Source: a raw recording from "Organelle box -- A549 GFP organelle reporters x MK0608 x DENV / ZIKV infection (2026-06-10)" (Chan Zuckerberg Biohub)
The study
Live human A549 lung adenocarcinoma cells carrying one GFP organelle marker and one mCherry virus reporter were imaged in 3D every 6 h, with or without dengue or Zika virus, in MK-0608 (a chemical inhibitor of viral genome replication) or its DMSO vehicle.

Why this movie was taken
It is one of 16 fields of well D2 (dengue virus plus 30 uM MK-0608); companion wells are infected with DMSO, or uninfected with either treatment. Nobody chose it for what it shows. Top left: GFP-TOMM20 (mitochondrial outer membrane), maximum projection that may not span the whole cell depth. Top right: label-free phase, one plane. Bottom left: mCherry pAL40, a DENV infection sensor; from general knowledge, not the record, such sensors are anchored in the endoplasmic reticulum and move into the nucleus once cut by the viral protease. Bottom right: merge, GFP green, mCherry magenta. Four frames at 0, 6, 12 and 18 h after the first, itself a few hours after virus addition (exact delay and dose not given). 0.352 µm per pixel; gamma 0.7, fixed contrast, bright parts can saturate; no bleaching, drift or focus correction. Cells can move, divide or detach unseen between frames.

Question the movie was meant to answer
With virus and MK-0608 both present, do the sensor's location and brightness, the mitochondria or the cells' shape and number change over 18 h, and in which cells?

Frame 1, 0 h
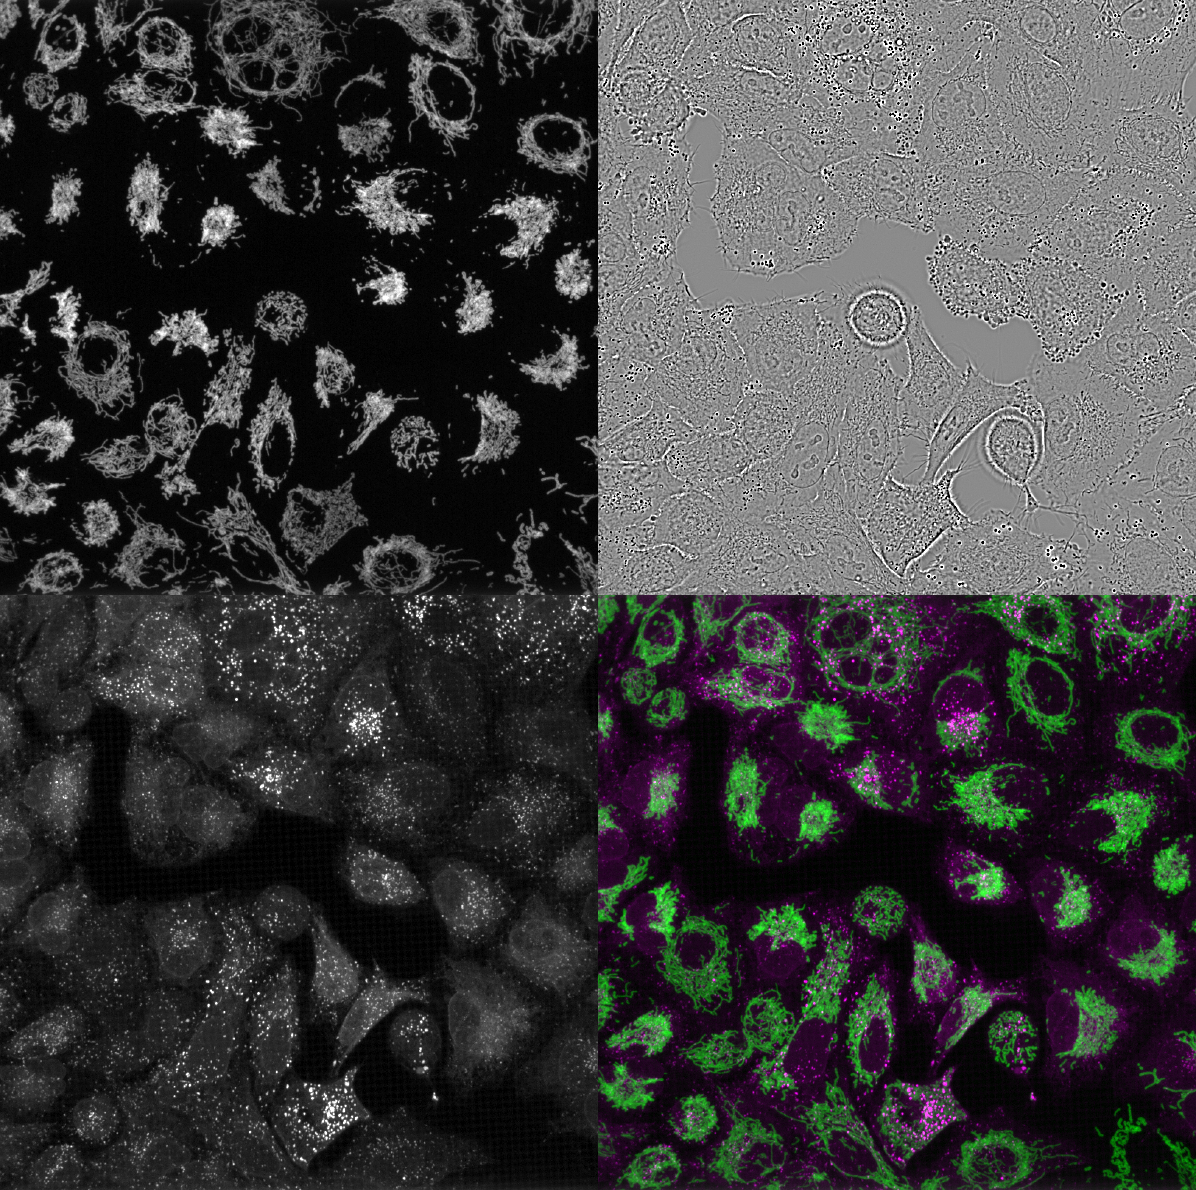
These A549 cells are lung epithelial tumour cells, here forming a nearly closed sheet around a winding cell-free gap. Dengue virus normally enters by endocytosis and translates its genome at the ER. The resulting NS2B-NS3 protease helps process the viral polyprotein, while NS5 copies the RNA. MK-0608, a nucleoside analogue, is known to stop that copying but not entry or first translation, so little protease should build up. If pAL40 works like related sensors, cleavage would send mCherry from the ER into the nucleus; the test is whether any cell escapes the block.

No nucleus clearly stands out with concentrated mCherry now, so there is no convincing sign of protease activity. The sensor is dim and diffuse, uneven between cells, with bright puncta that are probably lysosomal or aggregated reporter rather than infection. A few nuclei nearly match their cytoplasm, which projection through the cell could explain.

Mitochondria, marked by TOMM20, differ before any change is seen: some cells spread long tubules around the nucleus, others pack a dense mass to one side. One large cell near the top encloses several rounded voids, perhaps multiple nuclei. Two phase-bright round cells by the gap have short, scattered mitochondria, fitting mitosis, though detachment is possible.

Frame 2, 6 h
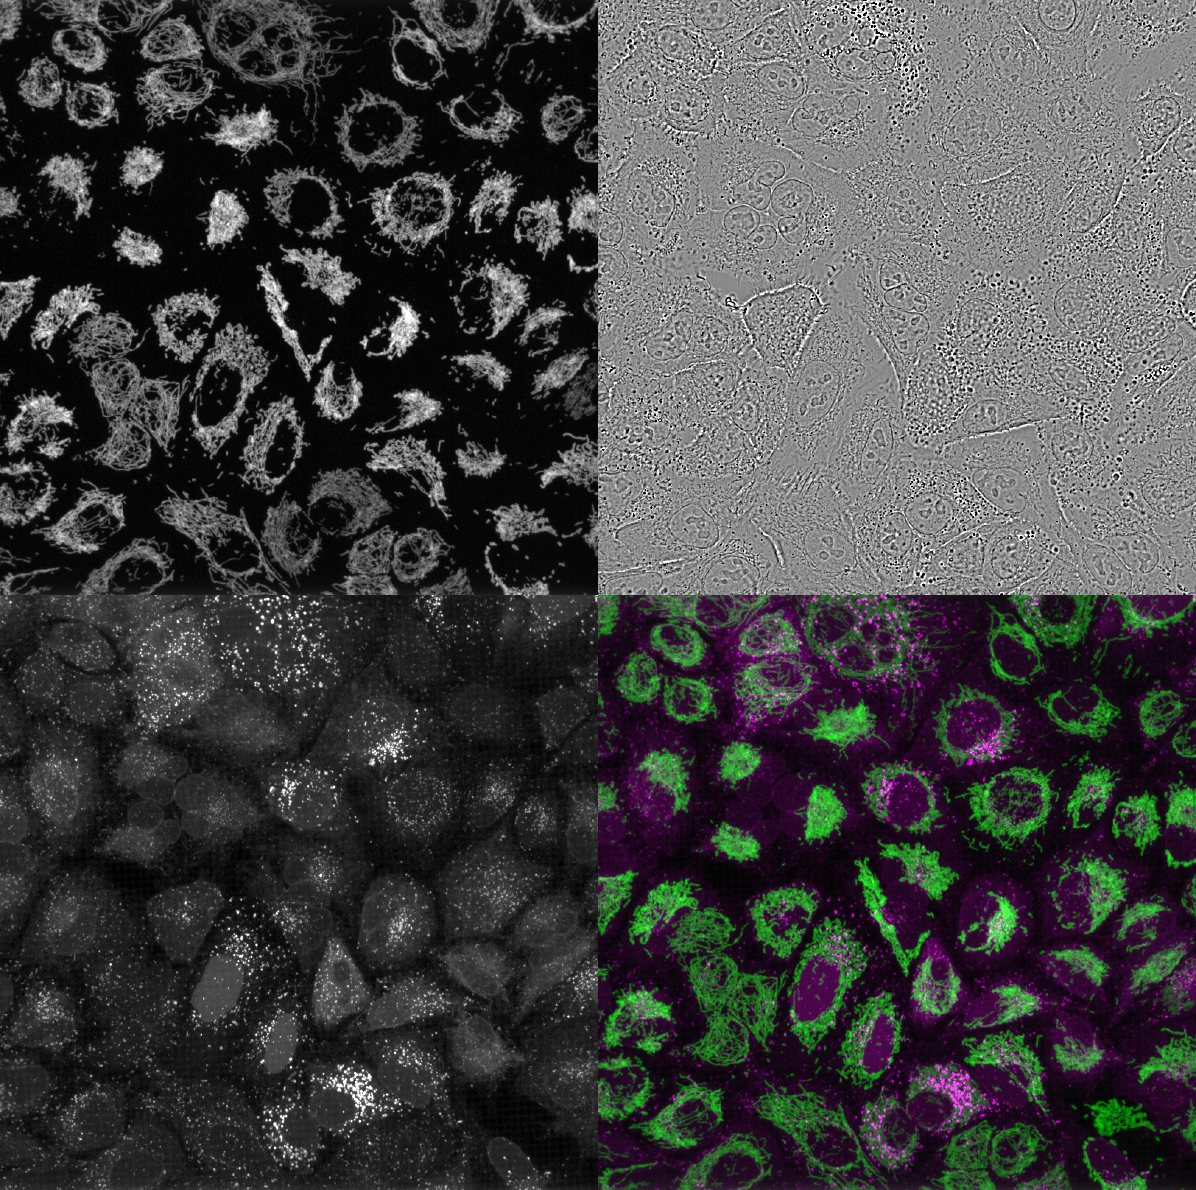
The sensor has now moved into the nucleus in at least two cells, which suggests dengue protease is active there despite MK-0608. These elongated neighbours, below the former gap, have nuclei evenly filled with mCherry, over four times their dim surroundings, as expected if cleavage frees the reporter from the ER. A nucleus at the lower edge may be a fainter third. Most cells show no such shift, whereas in companion vehicle-treated dengue fields more than half of the nuclei have filled by this time. The drug is therefore probably holding most cells back. The early few may be poorly blocked, or translation of incoming genomes alone may make enough protease. Reporter leakage is unlikely, because uninfected companion fields, with or without drug, show no nuclei filling like this.

Mitochondria in the two positive cells still form tubular rings around the nucleus, much like those of negative neighbours, so TOMM20 shows no distinct virus-linked change.

The sheet has nearly closed by cell spreading. The two rounded cells are no longer evident, and where one puncta-rich cell lay, two adjoining cells now share its bright puncta and dim mitochondria, probably daughters of an unseen division. Growth therefore seems to continue under drug and virus. Along the former gap, sensor-negative cells hold clustered, lobed nuclei, so misshapen nuclei here do not depend on sensor cleavage.

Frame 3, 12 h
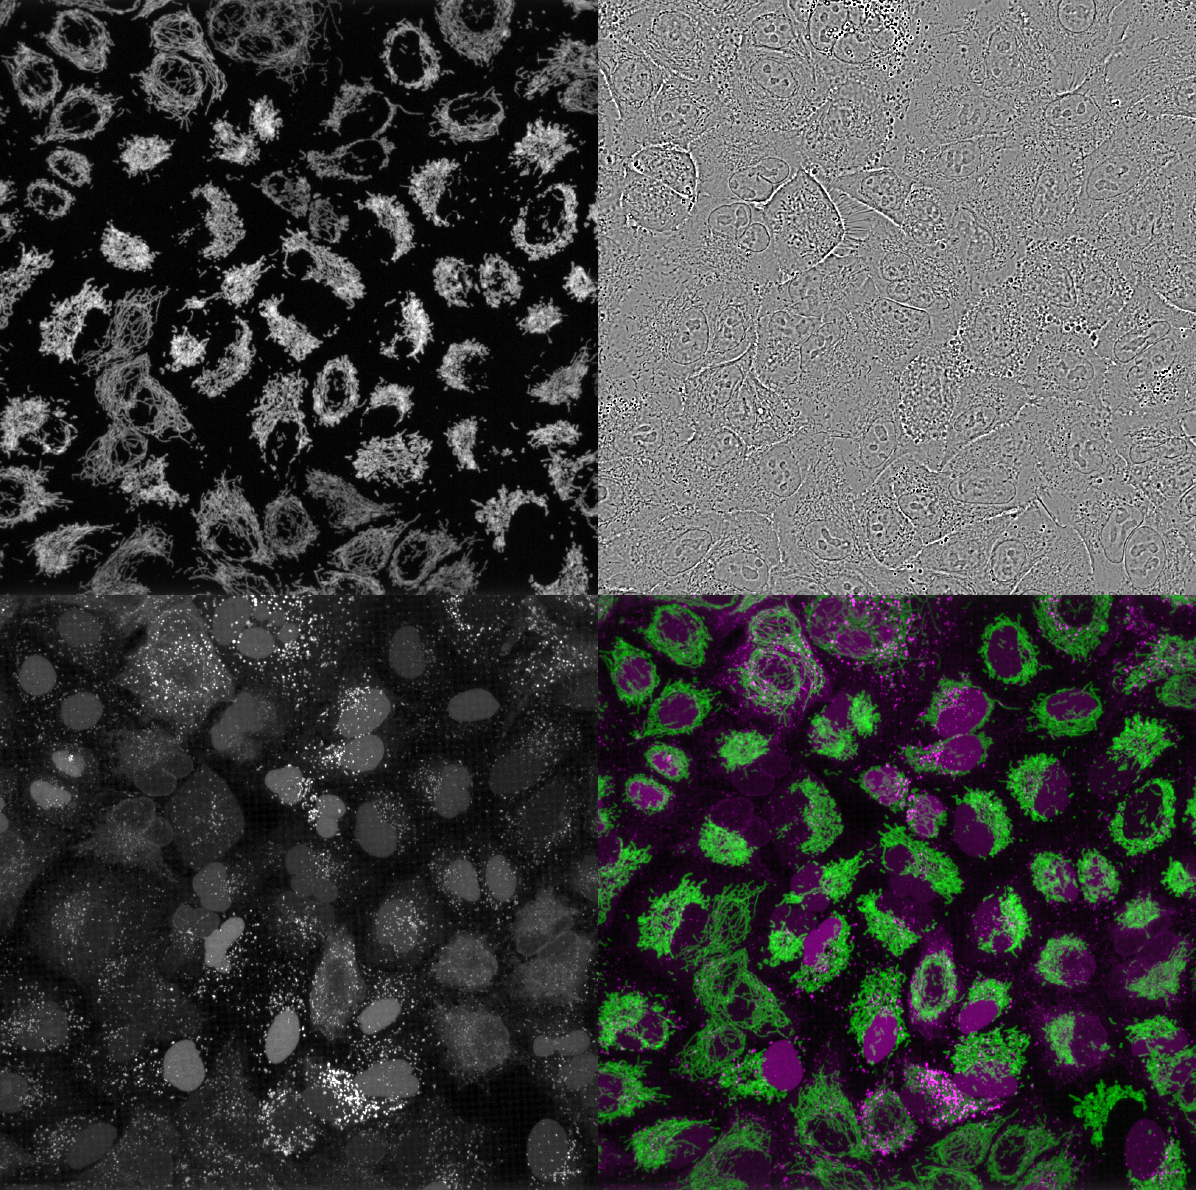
Sensor cleavage has spread from a few cells to more than half of this sheet, about 35 of 55 readable nuclei, so dengue protease is probably now active in many cells despite MK-0608. Nuclei across the field are filled with mCherry while their cytoplasm has dimmed, which fits reporter moving from the ER rather than simply being made in greater amounts. The positive cells at 6 h therefore look like early responders, not rare escapees. The response still lags the companion vehicle-treated dengue fields: strong sensor signal covers about 9-10% of two drug-treated fields, against 16-17% of two vehicle fields. RNA copying may thus be slowed but not stopped, or protease translated from incoming genomes may slowly cut enough reporter. Uninfected cells show no such filling, which makes leakage unlikely.

Some cells still hold out, including a spindle-shaped one whose sensor surrounds a darker nucleus. In the large cell near the top, several rounded nuclei now fill with mCherry, supporting the multinucleate reading.

TOMM20 crescents beside positive nuclei are common, but negative cells had them earlier, so they are not clearly viral. The sheet is confluent and mostly flat, but one cell on the former gap has drawn up into a thick, angular body with sensor throughout and no visible nuclear outline, possibly preparing to divide. Nearby, a small pair with compact mitochondrial rings and filled nuclei is probably a recent division. There is no obvious cell death.

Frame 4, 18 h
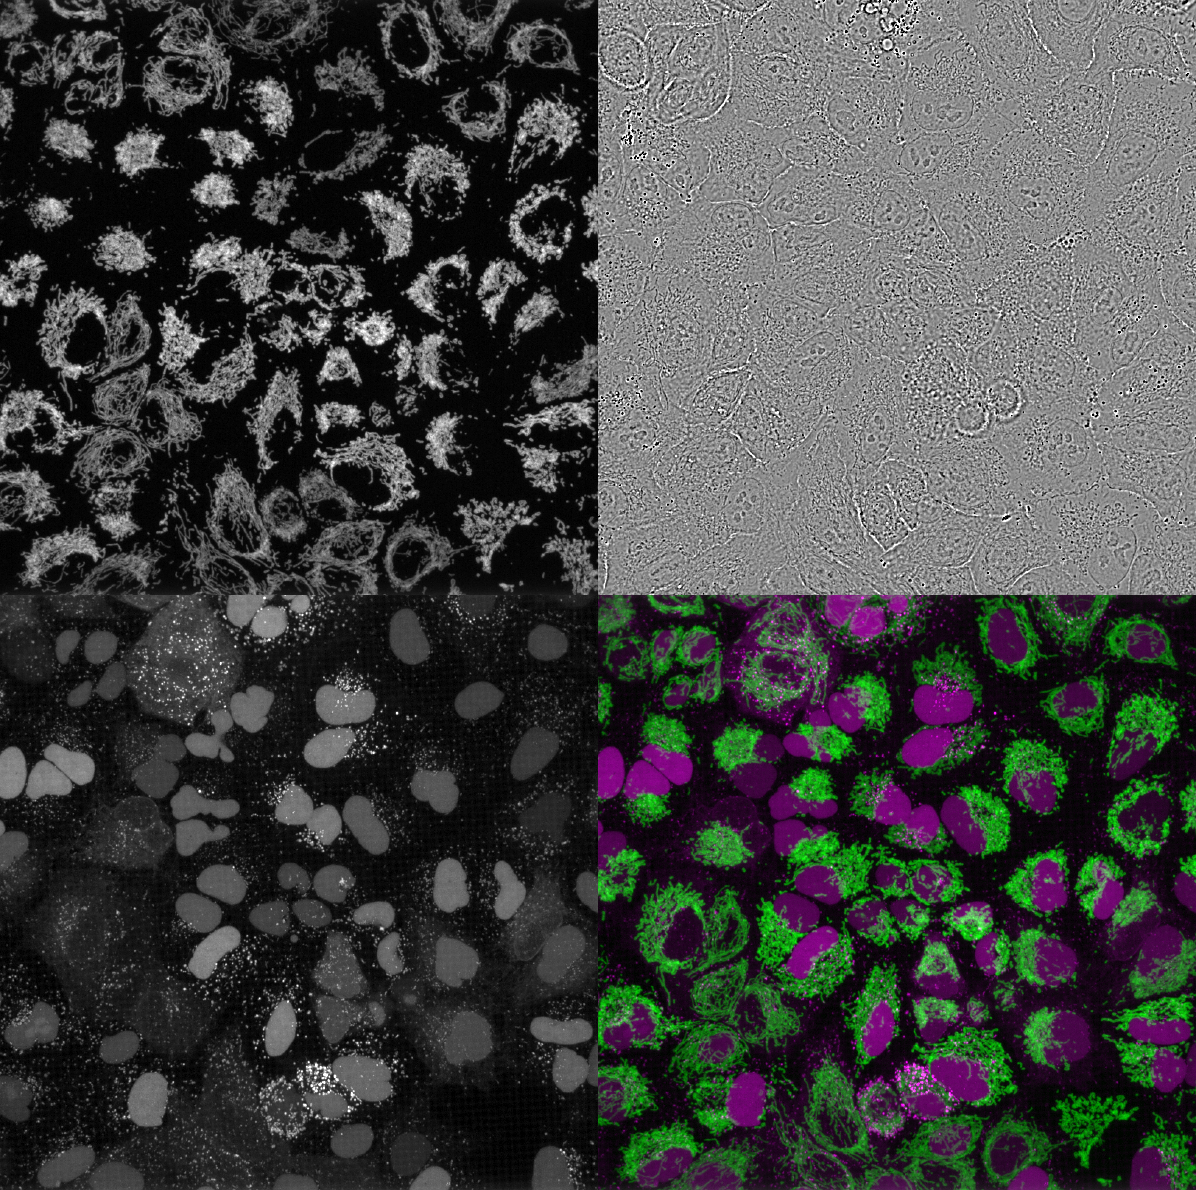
The system has moved further toward cleaved sensor: about 56 of 67 readable nuclei are now filled, typically about 1.4 times brighter than filled nuclei 6 h earlier, and many cells have lost most of their cytoplasmic haze. Continued cutting of ER-held reporter would do this, and nuclear import would keep concentrating it. Sustained accumulation argues against a brief burst of protease, though long-lived enzyme from incoming genomes or an incomplete drug block could each supply it. Uninfected companion cells keep diffuse sensor at this time, so leakage and fading do not explain the change.

Holdouts persist. The large puncta-rich cell near the top keeps diffuse sensor, as does a cluster of adjoining cells with long, fine mitochondrial tubules, perhaps because they are uninfected or infected late. A cell near the lower edge has stubby, looped mitochondria but almost no mCherry, so it cannot report either way; a similar dim cell there had such mitochondria at 0 h, so this is probably not a late viral effect.

Where the spindle-shaped holdout lay, two small cells with diffuse sensor sit beside two rounded bodies about 11 µm across, each with sparse mitochondria and a tiny mCherry spot. Abnormal division or early death could produce them. Near the place of the thick, angular cell lie two mirror-image dumbbell nuclei, probably its daughters. In one corner a rounded cell with scattered mitochondria and diffuse sensor is probably in mitosis, when nuclear envelope loss would release any nuclear reporter. The sheet stays confluent, and positive cells retain mitochondrial rings and crescents without general fragmentation.

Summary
These A549 cells take up dengue virus, whose genome is first translated at the ER. MK-0608 should stop genome copying but not that first round; for Zika virus, the same compound acts when RNA replication begins (PMC4862633). At 0 h, pAL40 is dim, diffuse and punctate, with no nucleus clearly filled. By 6 h, at least two neighbouring cells have mCherry-filled nuclei and dim cytoplasm, the pattern a related ER-anchored reporter gives when dengue protease cuts it (PMC9640912). By 12 h about 35 of 55 readable nuclei have filled, and by 18 h about 56 of 67, generally brighter. Continued cleavage and nuclear import probably drive this, though only the reporter is seen. A minority hold out. TOMM20 shows rings, crescents and tubules throughout, without general fragmentation. Meanwhile, the cells close their gap almost completely by 6 h and stay mostly flat and confluent, with a few thick or rounded cells. Nuclei become more crowded and often paired, so growth probably continues through unseen divisions. Two small round bodies at 18 h could be dying cells or products of abnormal division.

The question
The sensor clearly changes place: nuclei fill in a few cells at 6 h, just over half at 12 h and most at 18 h, compared with none convincingly at 0 h. Nuclear brightness rises as cytoplasm dims, while holdouts, including a large puncta-rich cell near the top, stay diffuse. Companion fields make this probably virus-dependent: uninfected cells, with or without drug, keep diffuse sensor for 18 h. In two vehicle-treated dengue fields more than half of the nuclei fill by 6 h, so MK-0608 probably delays the response by roughly 6 h or more without preventing it. This field and another from the drug-treated well agree, but each condition is one well. Incomplete block and input-genome translation remain unseparated. Mitochondria show no consistent change tied to nuclear sensor; the share of small fragments stays near 5-6% of TOMM20 area and is similar in the other conditions. Cell number probably rises, but migration prevents a firm count.

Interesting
First, several holdouts, notably a cluster of adjoining cells, keep fine, dim TOMM20 tubules throughout. Their prior state may affect viral entry or translation, or sensor expression may simply be low. Confidence is low, because a multinucleate cell with similar tubules turns positive. Frequent imaging, then staining for viral protein and sensor, would test this.

Second, that multinucleate cell's several nuclei fill by 12 h, so one cytoplasmic source of cleaved sensor probably supplies them all. Such cells also present more ER to virus, which might change their timing. Confidence is moderate for the sharing and low for the timing; tracking many multinucleate cells with a membrane marker would test both.

Third, some positive nuclei at 18 h are lobed or dumbbell-shaped, two of them as mirror images that suggest sisters from a faulty division. Sensor-negative cells already had lobed, clustered nuclei at 6 h, and uninfected vehicle-treated cells have some too, so neither virus nor drug is required; A549 instability is likely. Whether infection makes them commoner is unknown, because filled nuclei show their outline far better. Confidence is high for the shape and moderate for the cause. DNA and lamin staining across all four conditions would help.

